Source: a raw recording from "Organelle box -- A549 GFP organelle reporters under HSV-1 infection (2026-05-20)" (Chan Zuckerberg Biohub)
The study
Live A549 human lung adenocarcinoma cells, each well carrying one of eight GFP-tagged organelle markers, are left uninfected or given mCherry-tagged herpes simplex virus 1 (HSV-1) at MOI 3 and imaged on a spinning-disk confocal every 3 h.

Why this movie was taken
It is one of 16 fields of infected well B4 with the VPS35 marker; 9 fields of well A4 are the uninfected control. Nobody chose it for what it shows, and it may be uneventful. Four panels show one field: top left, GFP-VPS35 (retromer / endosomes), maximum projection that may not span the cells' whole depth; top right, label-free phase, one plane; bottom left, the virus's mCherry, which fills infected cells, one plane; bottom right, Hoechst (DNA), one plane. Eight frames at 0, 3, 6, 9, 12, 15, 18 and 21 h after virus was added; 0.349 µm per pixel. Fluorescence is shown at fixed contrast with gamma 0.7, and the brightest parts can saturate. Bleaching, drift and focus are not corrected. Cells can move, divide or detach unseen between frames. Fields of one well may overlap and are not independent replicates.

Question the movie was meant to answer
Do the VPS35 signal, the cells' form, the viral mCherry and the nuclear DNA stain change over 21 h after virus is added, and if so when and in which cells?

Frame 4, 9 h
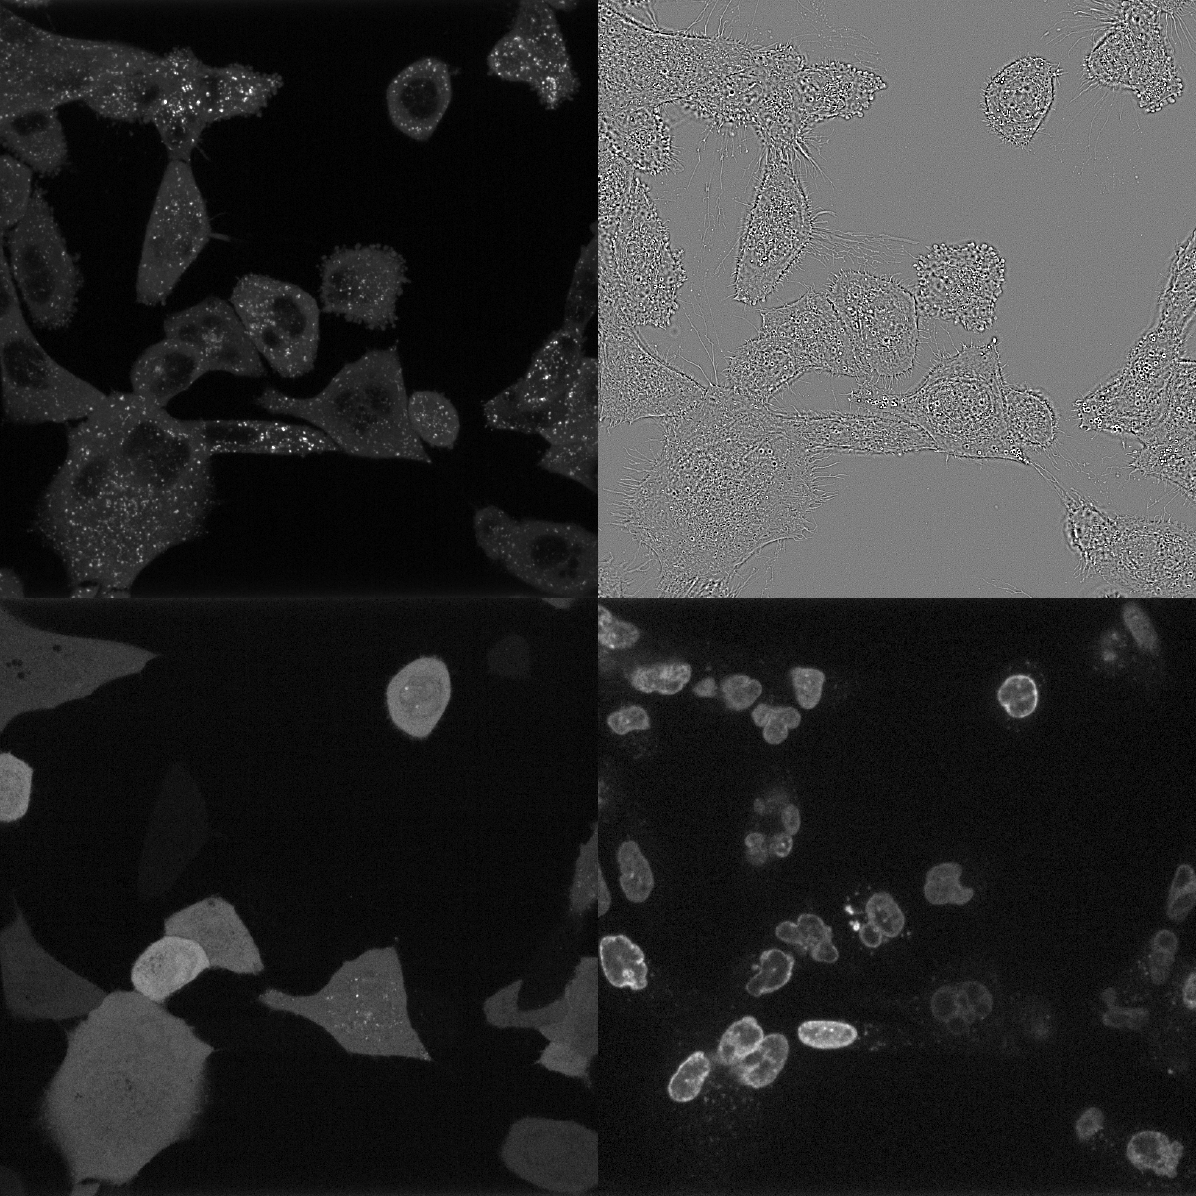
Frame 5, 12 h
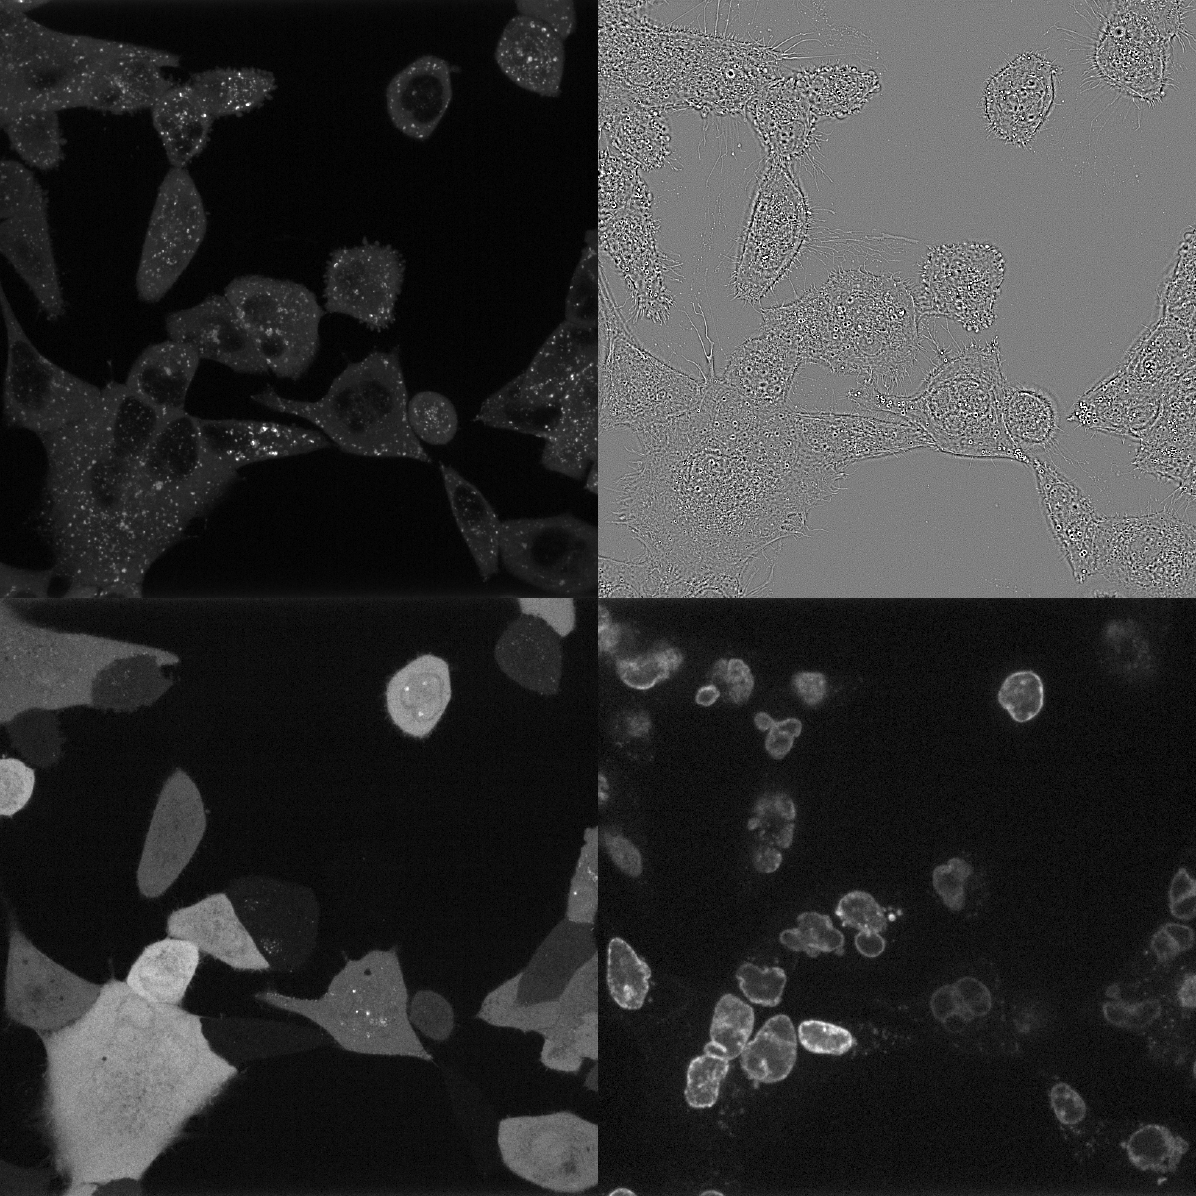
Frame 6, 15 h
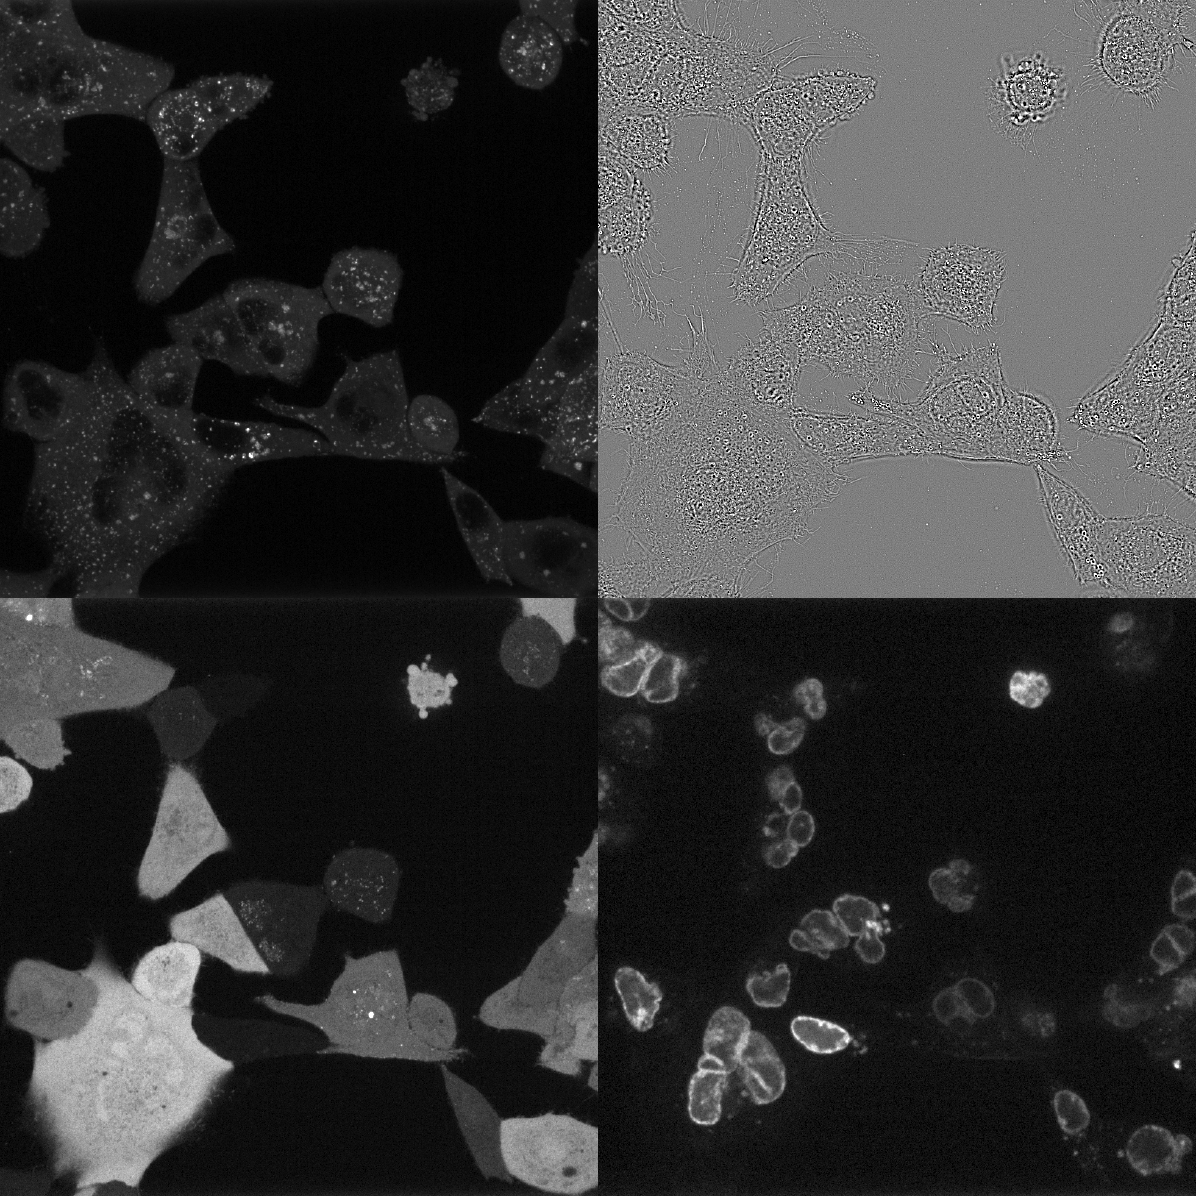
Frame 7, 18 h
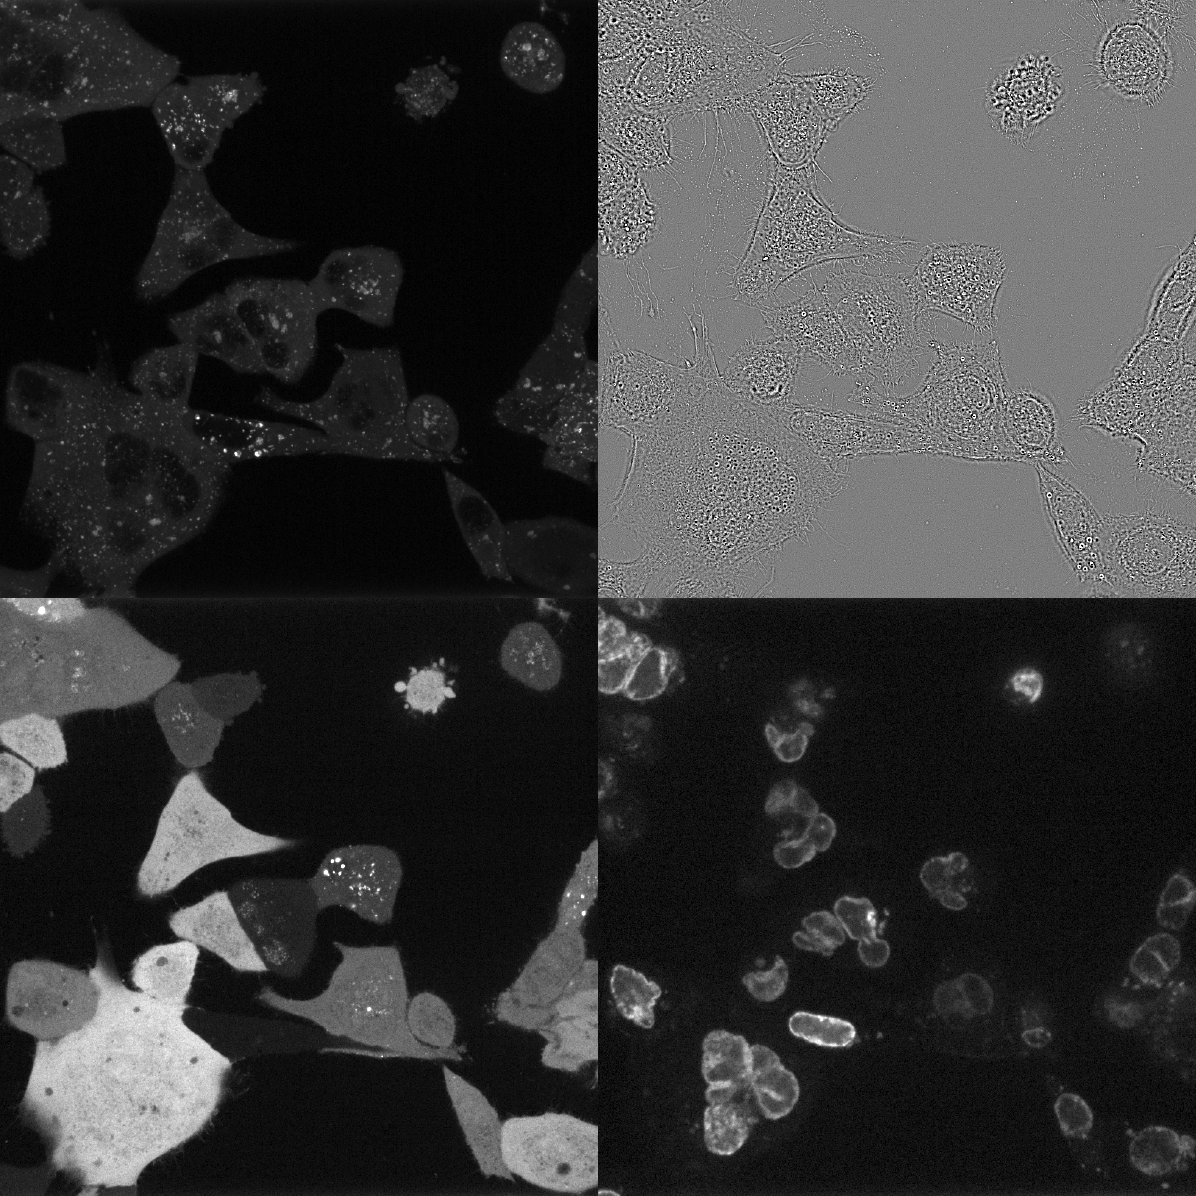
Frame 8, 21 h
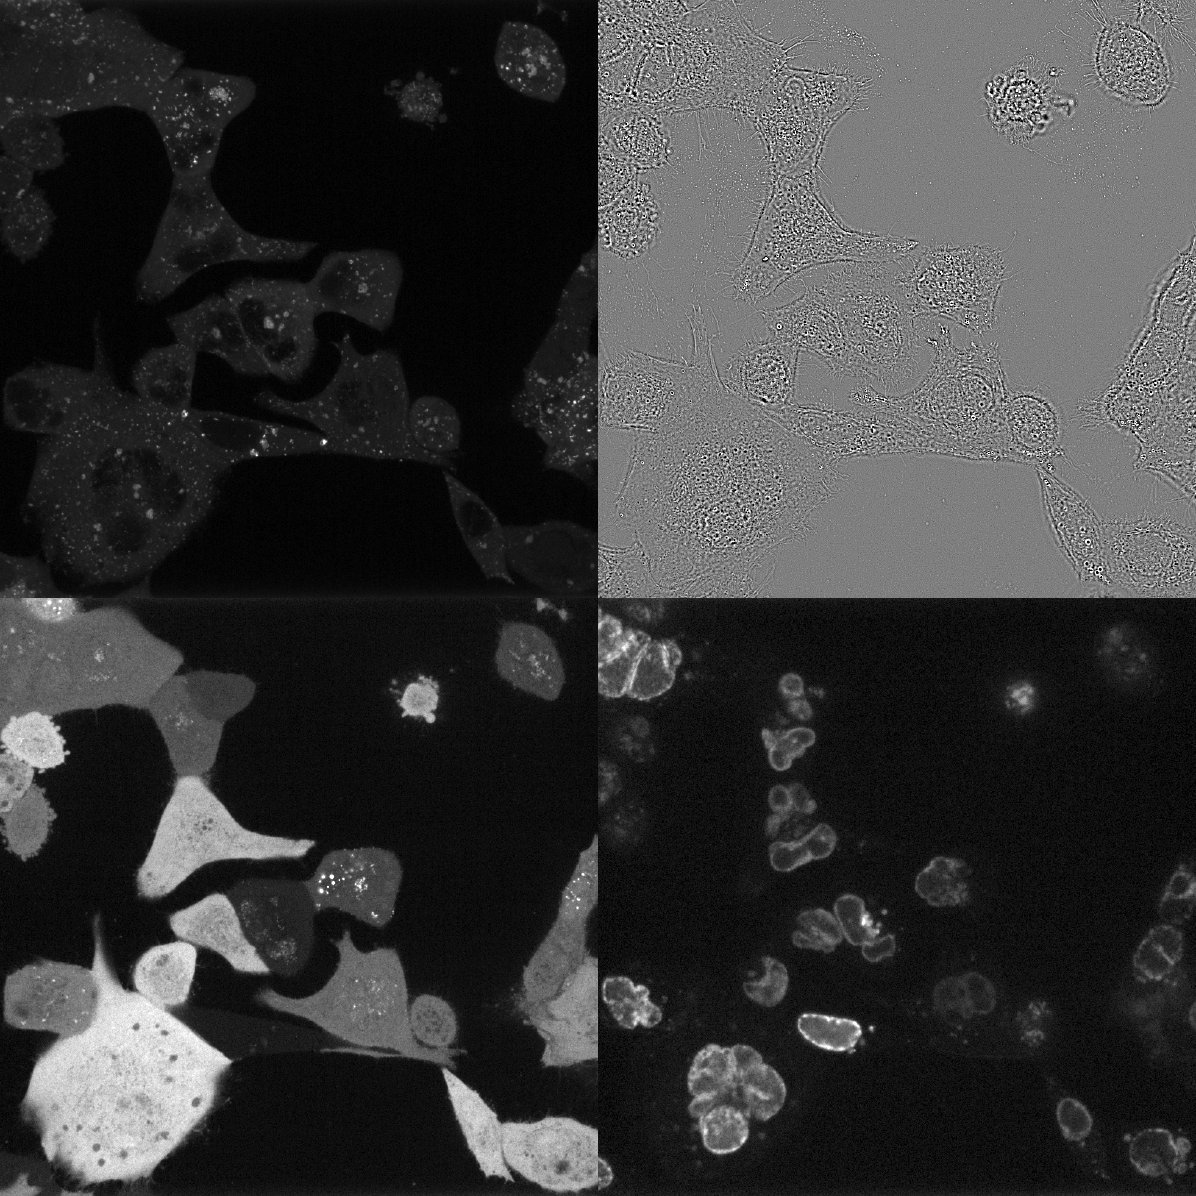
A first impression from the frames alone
A cell with a strong infection-type DNA rim stays almost without viral reporter. In the frames this cell turns only faintly mCherry-positive at 12 h and then stops rising, yet its DNA gathers into one of the strongest rims in the field by 15 h and stays that way to 21 h. It also keeps bright VPS35 puncta between two brighter infected cells. From established knowledge, chromatin margination accompanies expansion of HSV-1 replication compartments. Inference: nuclear remodelling and reporter output are uncoupled here, through blocked late expression, a reporter-defective genome, or a non-viral nuclear state. Its nucleus is already compact and bright before mCherry appears, which keeps the non-viral reading open. If the viral reading holds, mCherry-based counts would miss infected cells.

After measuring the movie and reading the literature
Dim viral reporter, fully remodelled infected nucleus
In one of about 50 to 70 nuclei measured per time point in a herpes-infected well, host DNA was pressed to the nuclear edge as strongly as in bright infected cells, although the red viral reporter had stopped at about a tenth of the typical level.

One cell carries this finding, and no viral stain exists to say why it looks as it does. Late in herpes simplex infection the host's DNA is pressed against the nuclear edge as viral replication compartments grow (published live imaging). The first reader saw such a rim in a cell with hardly any viral mCherry, and the pixels confirm it.

The cell's mCherry was absent at 6 h, barely above glow at 9 h, reached 22 units over the uninfected level at 12 h and stayed at 22-25 to 21 h, while median nuclei reached 220-330. Its DNA rim rose from 1.2 times the core at 6 h to about 2.3 at 15-21 h, among the five strongest of 55-67 nuclei, and its nucleus swelled from 172 to 236 square micrometres. The signal has the cell's own sharp outline.

The rim goes with infection. It exceeded 1.54 in 0 of 319 uninfected nuclei. A second rim measure agrees for 15-21 h but is less clean: uninfected nuclei reach 2.04, and the cell shows 2.6-2.8. At 9 h it lies within controls by both, so the rim cannot be said to precede the reporter.

Is this a special, uncoupled state? Stopping early is not special: about 10 of 36 tracked nuclei, this one included, had nearly finished their mCherry rise by 12 h. The amplitude is. The cell lies about 2.9 standard deviations below the log mean, and the next full-size strongly rimmed nuclei are at 99 or more by the first measure. Only the second measure adds a dim neighbour at 50-64. Across all nuclei, rim and mCherry are weakly but positively related (rho 0.10-0.36), which does not favour general uncoupling. None of three other infected fields had a matching cell.

The nearest paper followed mCherry virus in single cells and found a lasting spread of brightness that tracks genome number (PMC5161387). It measured no chromatin rim in the passages read. Cells known to abort early stop before replication compartments, which this nucleus argues against.

My reading, at about 65%, is an ordinary infection at the low end of reporter output; a faulty reporter (15%) or expression stalled after replication began (12%) remain open. The nucleus was unusually bright before infection, so host state may matter. Single-plane imaging rules out projection as the cause. Finally, a threshold set on uninfected wells would count this cell, so the worry about missed cells is overstated.

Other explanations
1. Defective, silenced or lost reporter in a working genome: about 0.15. For: explains the gap between this cell and other strongly rimmed ones. Against: still needs a source for the weak mCherry; no marker tests it.
2. True uncoupling, expression stalled after viral DNA replication began: about 0.12. For: rim grows from 1.67 to 2.3 (metric 2: 2.1 to 2.6-2.8) while mCherry stays at 22-25. Against: early plateaus occur in about 9 other tracked nuclei; one reporter cannot report late genes.
3. Non-viral compaction or dying cell: about 0.04. For: very bright nucleus from 0 h. Against: nucleus grows, cell stays spread, 0 of 319 controls.
4. mCherry passed in by brief fusion or a bridge: about 0.03. For: one step, then flat. Against: no bridge seen; 3 h spacing cannot exclude it.
5. Optical or processing artefact: about 0.01. mCherry and Hoechst are single planes, so neither projection nor averaging made the pattern. A whole-cell amount is not measured, but nucleus and cytoplasm are equally dim in a plane where the nucleus is sharp. Glow is excluded at 12-21 h, not for all of the 9 h value. Saturated Hoechst (about 1% of pixels late) would lower the rim. GFP is a projection, so VPS35 ranks are weak evidence. The gap of 3 h hides exact timing.

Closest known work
Nearest: PMC5161387 (opened): mCherry HSV-1 in Vero cells and fibroblasts; single-cell fluorescence varies, keeps its rank through infection, and correlates with the number of replicating genomes and with a late UL25 reporter. Same: broad, lasting spread including dim infected cells. Differs: no host-chromatin measure in the passages read; dim cells there are low expressors. The present virus's promoter is unknown. Left as new: one dim cell with a full chromatin rim, followed over time.
PMC6832731 (opened): live Hoechst plus EYFP-ICP4; compartment growth and chromatin margination run together. Differs: no dim-reporter class in the passages read.
PMC6570482 (opened): extreme single-cell variation; ICP4-positive aborted cells stop before replication compartments. The strong rim here argues against that class.
PMC10374626 (opened): cell state predicts HSV-1 outcome; relevant to pre-existing state only.
PMC7948757 (opened): dual-reporter staging; nothing matching in the passages read.
PMC5378911 and PMC8673650 (not opened, abstracts only): chromatin margination in HSV-1 infection.

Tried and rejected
Bright nuclei giving false rims: rejected (controls rho -0.17; bright smooth controls max 1.30).
mCherry as glow or autofluorescence: rejected at 12-21 h.
A separate high-rim, low-mCherry group: not shown; 1 cell, or 2 by looser cuts.
Rim preceding mCherry: not supported, 9 h rim is inside controls by both metrics.
"mCherry counts would miss it": overstated. From 12 h it exceeds all 319 uninfected nuclei (raw about 31-33 against 11.7), so a control-based threshold counts it.
Segmentation robustness: three thresholds give the same target rim at 18-21 h (2.5-2.65); at 15 h one threshold lost the target.
Limits: lobed nuclei are split, lobes under 900 px give unreliable rims in metric 1; the 12 and 15 h masks of a check merged or failed and are discarded for nuclear mCherry; some tracking links are wrong; one infected well, one uninfected well, 2 of the control movies.

